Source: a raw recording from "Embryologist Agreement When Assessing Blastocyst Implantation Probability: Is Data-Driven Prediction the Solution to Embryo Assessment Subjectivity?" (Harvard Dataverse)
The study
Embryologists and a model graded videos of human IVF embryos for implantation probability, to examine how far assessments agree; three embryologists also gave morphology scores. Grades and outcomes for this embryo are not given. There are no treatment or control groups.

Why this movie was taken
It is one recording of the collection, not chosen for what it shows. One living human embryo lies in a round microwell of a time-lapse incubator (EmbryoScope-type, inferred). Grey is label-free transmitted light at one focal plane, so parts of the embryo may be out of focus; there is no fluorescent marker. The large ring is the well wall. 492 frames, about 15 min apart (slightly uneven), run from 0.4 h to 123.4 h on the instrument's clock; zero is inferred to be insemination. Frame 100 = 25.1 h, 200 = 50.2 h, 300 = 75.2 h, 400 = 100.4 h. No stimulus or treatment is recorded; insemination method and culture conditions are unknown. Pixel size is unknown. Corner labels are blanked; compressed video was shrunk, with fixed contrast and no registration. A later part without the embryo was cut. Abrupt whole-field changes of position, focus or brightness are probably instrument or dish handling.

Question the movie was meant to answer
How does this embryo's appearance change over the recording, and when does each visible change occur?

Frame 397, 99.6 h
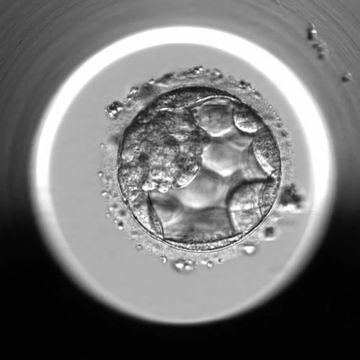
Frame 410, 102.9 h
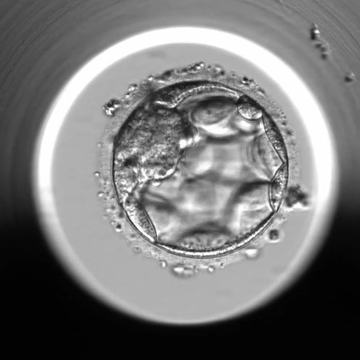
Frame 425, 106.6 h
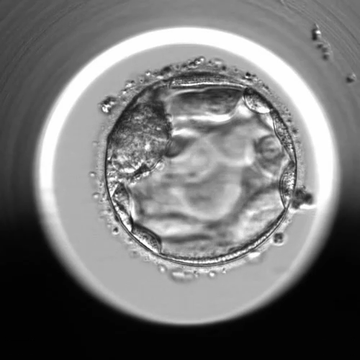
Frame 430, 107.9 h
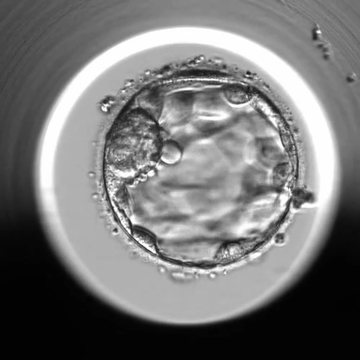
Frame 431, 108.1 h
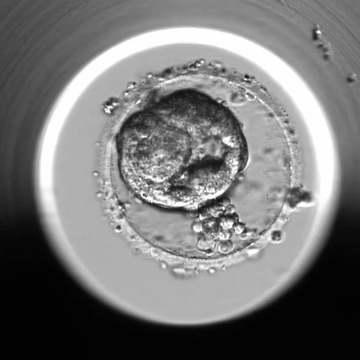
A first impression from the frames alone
The blastocyst widens about three times faster after collapse than at similar sizes before it. Seen: the notes' measurements give about 7% diameter in 3.3 h (99.6-102.9 h) and 8-9% in 3.7 h (102.9-106.6 h), roughly 2% per hour. After collapse they give about 14% in 2 h (110.4-112.4 h) and 14-16% in 2.5 h (112.4-114.9 h), roughly 6-7% per hour, even while passing the former maximum. Growth then slows to about 2% per hour. So the embryo is not simply repeating its first inflation. Inference: a zona softened by prior stretch, an already built and larger trophectoderm with more pumps, salt retained in the cavity, or a tighter seal after repair could each explain it. The last interval argues against mere unfolding of slack wall. The notes gave each rate but never compared them at matched size.

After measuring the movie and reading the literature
Collapsed human embryo refills about three times faster
After its fluid cavity suddenly collapsed, this one human embryo refilled about two and a half to three times faster than when it first passed through the same sizes, stayed fast while meeting its shell again and for a while past its old maximum, and then slowed; why is not known.

What could not be tested comes first: no pump, leak, pressure or zona stiffness was measured, and only three other movies were available. The rate difference is seen; its cause is not.

A human blastocyst grows by pumping salt, and so water, into a cavity lined by trophectoderm, and stretches the zona as it does. This embryo inflated, collapsed between two frames at about 108 h, and inflated again. At matched radii of 84-96 px the outline widened at 1.9-2.3 px/h before and 5.5-6.0 px/h after collapse, 2.5 to 3.2 times faster (overlays). As volume, the first inflation ran mostly at 40-53 thousand px^3/h, rising to 79 before collapse; the second ran at 130-176. A different tracker gives about 138 for the later part, still well above 79.

The emptied zona recoiled from about 99 to 84 px before the embryo met it again. Around contact the volume rate dipped from 149 to 130 and recovered; past the former maximum it eased from 176 to 158. Eye readings suggest a halving only after about 115 h.

Unfolding of slack wall cannot explain this, because the outline includes the wall. Pressure relief with a softened zona can: the dips have the right sign and the zona may have yielded for good (about 35%). Ageing with more pumps is possible, since the first inflation was already speeding up (about 20%). I slightly prefer a temporary change in transport, through faster pumping or less leak (about 40%), because the brake at zona contact is small and the rate past the old maximum stays above the old peak.

Counting events narrows the claim. Faster growth followed 1 of 1 full collapse, 2 of 2 contractions that opened a gap from the zona, and 0 of 3 small dips. KWGY_765 grew at 6.25 px/h after its second contraction against 3.44 at first, but scarcely grew after its first; DFSR_795 did not clearly speed up; XPPH_1178 never expanded. The size split was made after seeing the data.

The single focal plane and sphere assumption may bias the first hour after collapse, but not the near-round outlines that were matched.

The record does not mention expansion rates, and the paper was unavailable. Most human embryos are known to re-expand within 3 h of collapse. The nearest result is the zebrafish ear, where puncture raises inflow, which decays as size returns. What remains is a matched-size measurement in one human embryo, with a rate that outlasts zona contact: a new case of a known kind.

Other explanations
1. Pressure relief with zona and/or wall softening: same pump, less back-pressure (about 35%). For: the zona visibly recoils; it had not returned to its early size (first radius about 79 px, recoiled to 84), compatible with lasting yield; small dip at recontact and fall after the maximum; published fluid-flux feedback (PMC6773445). Against: the brake at recontact is small and brief, and the rate past the former maximum stays above the pre-collapse peak. Not excluded.
2. Developmental maturing unrelated to collapse (about 20%). For: the first inflation was already accelerating, 47 to 79 in its last 2-3 h; DFSR also accelerates without a full collapse (38 to 88). Against: 79 to about 134 within the first hour after collapse looks like a step, though the early collapsed outlines are the least certain; KWGY jumps at a contraction; main slows again after 115 h.
3. Measurement or handling artefact (under 5%): regular times, overlays on the edge, same slopes in an independent kymograph.
4. Unfolding of a slack wall: excluded as sole cause (outer volume; growth past former maximum).
5. Retained salt in the residual cavity: not testable here; expected to fade with dilution, while the rate is sustained about 6.5 h.

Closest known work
Nearest, passages opened: PMC6773445, punctured zebrafish ear vesicles refill faster than the unpunctured side, attributed to pressure negatively regulating fluid flux. Same: fluid loss, then faster inflow. Differs: there flux decays gradually as size is restored; here it stays raised until after the former size is passed; human, spontaneous, same embryo at matched size.
PMC11247853 (passages opened): human collapses; most re-expand within 3 h, mean recovery 1.0 h. Fast refilling is thus implied; rate at matched size not in the passages read; junction closure after tension relief is proposed.
PMC6334947 (passages opened): re-expansion rate of thawed human blastocysts correlates with trophectoderm cell number; no before/after comparison in the passages read.
PMC8933899 (passages opened): expansion rates that ignore collapses; suggests including them in future.
PMC11595650 (passages opened): expansion and zona thinning; collapse only mentioned.
PMC6993169 (passages opened): collapse and pregnancy; cites mouse work that Na/K-ATPase demand rises after strong collapse.
PMC10546075 (passages opened): review; no rates in the passages read.
PMC12043133 (passages opened): sodium in mouse trophectoderm; no rate comparison.
Chan et al. 2019 (mouse) is cited in PMC6773445 but was not found or read and may already cover the principle.
What is left as new: a within-embryo, matched-size rate ratio in a human embryo, and persistence through zona contact and past the former maximum.

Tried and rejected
Evidence against my reading: 3 of 5 events without speed-up; dip 149 to 130 at zona recontact and fall 176 to 158 past the maximum; first inflation and DFSR already accelerating; size grouping of events made afterwards. A further small drop in the main fit (frames 384-385, 80.9 to 78.1 px) was followed by slow growth (20-24); it may be a fit jump and is not counted.
Rejected measurements: automatic fit after frame 458 (edge jumps), replaced by eye readings; first fits of DFSR and early KWGY, redone with corrected seeds; KWGY rates of a check, superseded by; the 96-99 px bin.
Could the image processing produce it? The movies are a single focal plane, shrunk and compressed, and r cubed assumes a sphere. Flattening of the collapsed embryo could bias the first post-collapse hour. The matched bins compare near-round outlines with no averaging across embryos, and a 2.5-fold difference in diameter growth is visible in the raw frames, so this is not expected to create it. Out-of-plane shape was not tested.
The searches found no within-embryo matched-size comparison, but cover only open titles and abstracts.

